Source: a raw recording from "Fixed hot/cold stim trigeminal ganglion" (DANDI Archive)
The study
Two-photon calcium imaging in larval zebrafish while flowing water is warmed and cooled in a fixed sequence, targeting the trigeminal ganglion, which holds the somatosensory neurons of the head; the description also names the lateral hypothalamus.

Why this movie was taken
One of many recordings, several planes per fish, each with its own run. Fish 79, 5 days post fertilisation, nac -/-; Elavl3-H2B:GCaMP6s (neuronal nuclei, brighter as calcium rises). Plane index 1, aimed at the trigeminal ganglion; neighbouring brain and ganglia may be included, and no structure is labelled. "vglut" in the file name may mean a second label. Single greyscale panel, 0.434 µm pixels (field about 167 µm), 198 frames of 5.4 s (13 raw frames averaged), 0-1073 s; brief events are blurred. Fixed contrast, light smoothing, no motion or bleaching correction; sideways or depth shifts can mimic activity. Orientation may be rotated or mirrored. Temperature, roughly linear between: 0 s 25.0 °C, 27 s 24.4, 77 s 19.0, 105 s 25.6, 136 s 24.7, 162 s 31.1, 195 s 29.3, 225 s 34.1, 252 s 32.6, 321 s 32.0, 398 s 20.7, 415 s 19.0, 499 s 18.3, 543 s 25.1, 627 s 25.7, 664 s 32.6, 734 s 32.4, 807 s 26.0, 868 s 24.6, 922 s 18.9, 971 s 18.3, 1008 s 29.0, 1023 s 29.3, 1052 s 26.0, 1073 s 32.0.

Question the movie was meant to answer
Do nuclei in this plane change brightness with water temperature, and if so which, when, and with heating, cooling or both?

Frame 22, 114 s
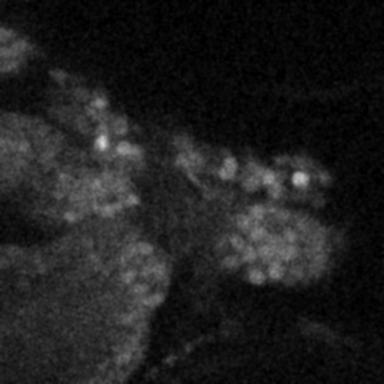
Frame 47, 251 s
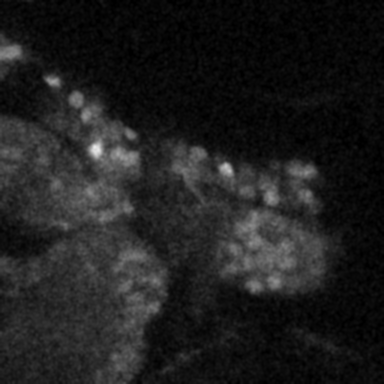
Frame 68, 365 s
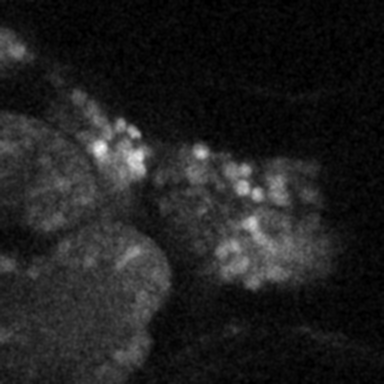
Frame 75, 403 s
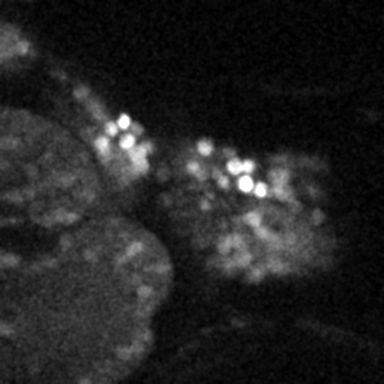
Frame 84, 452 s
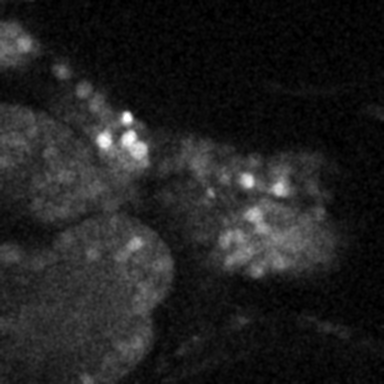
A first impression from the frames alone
Adapting and sustained cold signals lie in two neighbouring cell groups. Seen: most cold-recruited strip nuclei fade within about 10-50 s of the water levelling near 19 °C (414-452 s; 926-953 s). The outer-edge medial nucleus stays near clipping to about 512 s and again to about 980 s, then falls on rewarming. The contrast repeats in two long cold plateaus. Inference: separate phasic and tonic cold channels, perhaps different ganglia or subtypes, could report change and level in parallel. Clipping can hide adaptation in the medial cell.

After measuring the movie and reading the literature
Fading and lasting cold signals, mixed between groups
When the water stays cold, all 6 strongly cold-activated nerve cells measured in one cell cluster of a young zebrafish's head faded within the first long cold spell, while 3 of 5 in the neighbouring cluster stayed lit, a lean between the clusters rather than a clean split.

What remains untested comes first: no marker says which ganglion or subtype either group is, raw unclipped data were not available, and only three fish were seen.

During steady cold, all 6 strongly responding strip nuclei in this movie fade in the first long hold, while 3 of 5 medial nuclei hold and 2 fade. In the second hold 4 of 6 strip nuclei fade and 4 of 5 medial nuclei hold. Fitted strip fades last about 14-45 s, then 7-43 s, including nuclei that never clip. The outer medial nucleus has a clipped core, but a rim on its empty side with no clipped pixels does not fall in either hold. The first reader's observation stands.

Processing is unlikely to have made it. Within the holds the image matches the cold reference and fixed structure stays flat, so drift does not explain the fade; it does spoil most of the rewarming. Averaging over 5.4 s and slow indicator decay could lengthen the shortest fades only.

The interpretation is partly supported. A two-channel, two-group division fails: over six movies, in the first hold, 10 of 24 medial nuclei fade and 2 of 35 strip nuclei hold. A bias survives: 8 of 24 medial nuclei hold, and 31 of 35 strip nuclei fade. It remains among nuclei dim at rest (6 of 19 against 2 of 35). Behaviour looks like a property of the cell, since 35 of 42 nuclei keep their class in both holds. Against the bias, the second-hold order reverses in two of six movies, each with one nucleus in one group; plane 3 shows almost none in the first hold; planes of one fish may recount cells; and medial nuclei are brighter at rest. A sustained outer medial nucleus recurs in planes 2 and 0, probably the same cell, falling moderately in plane 0, and is absent from plane 3 and the other fish.

Adaptation is the best account of the fade. L41 decays while the water changes by less than 1 °C, and strip nuclei bright at 20-22 °C on cooling stay dark on rewarming. Early-peaking nuclei may also be tuned to rate or to intermediate cool. Mechanism is inference.

The record holds no results and no source paper was found. Dynamic and static cold responses are known in mouse corneal cold terminals (PMC4591370), and transient and persistent ones in flies (PMC10624821). This is a zebrafish case of a known kind; the spatial bias is the only possibly new part and needs markers, unclipped traces and more fish.

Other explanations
(1) Axial drift causes the fade: 5%. Against: correlation and fixed structure stay flat in both holds. Drift does confound most of the fall on rewarming.
(2) Clipping hides decay in M23: 5%. An unclipped, neighbour-free rim does not fall; in plane 0 a matching nucleus that is largely unclipped falls moderately, 0.79 to 0.63 over 415-490 s, which is against perfect persistence.
(3) Strip nuclei tuned to intermediate cool temperatures: 10% as sole cause. For: several peak at 20-22 °C before the water levels. Against: L41 decays while water is nearly constant (19.0 to 18.3 °C), and strip nuclei bright at 20-22 °C on cooling stay dark at 19.5-22.5 °C on rewarming (L46 0.93 vs 0.12, L36 0.70 vs 0.12). This does not separate rate coding from lasting adaptation.
(4) Two ganglia or subtypes with strict roles: under 5%; overlap in both groups, no marker.
(5) Resting brightness inflating medial retention: 25% for the bias. Medial median resting level 0.21, strip 0.13; resting level correlates weakly with retention (rho 0.27, p 0.04 first hold; 0.13, p 0.36 second); bias remains in dim nuclei.
(6) Indicator decay plus 5.4 s averaging: can stretch fades of 7-14 s, not 36-45 s (inference).

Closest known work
Nearest opened: PMC4591370, cold-sensitive nerve terminals of mouse cornea: a dynamic response to cooling, a static response at steady cold, silence on rewarming, modelled by TRPM8 desensitisation. Same: adapting and steady parts of cold coding and the cooling/rewarming asymmetry. Differs: both parts in one terminal, mouse, electrical recording, no cell-body map.
PMC10624821 (opened): reports that Drosophila cold receptor terminals show persistent calcium signals following absolute temperature and transient ones to cooling. Same: level and change in parallel. Differs: insect.
PMC7468449 (opened at keywords): cold-channel review; nothing on zebrafish in the passages returned. PMC7352406 (opened at keywords): trigeminal cold thermoreceptors, no spatial division in the passages returned.
PMC11459462 (not opened; abstract): Drosophila larval cool cells of two types with distinct calcium dynamics.
Left as new: the case in larval zebrafish cranial neurons and the possible medial bias of sustained cells. No such zebrafish paper was returned; the search covers titles and abstracts of open papers only.

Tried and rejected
Axial drift as cause of strip fading; saturation as cause of M23 persistence (neighbour-free rim); strict two-group division (counter-examples in both groups); simple band tuning (no relighting on rewarming). The first automated list contained duplicates and dim nuclei; a check replaces its group counts. Its stratified p values (0.03 and 0.009 here; other planes of this fish 0.09 and 0.14; other fish 0.03 and 0.70) treat nuclei as independent and are not relied on. Retentions above 1 are nuclei that rose late, so medians and classes are used. The return to warm was not used as evidence of level coding after the plane shift.

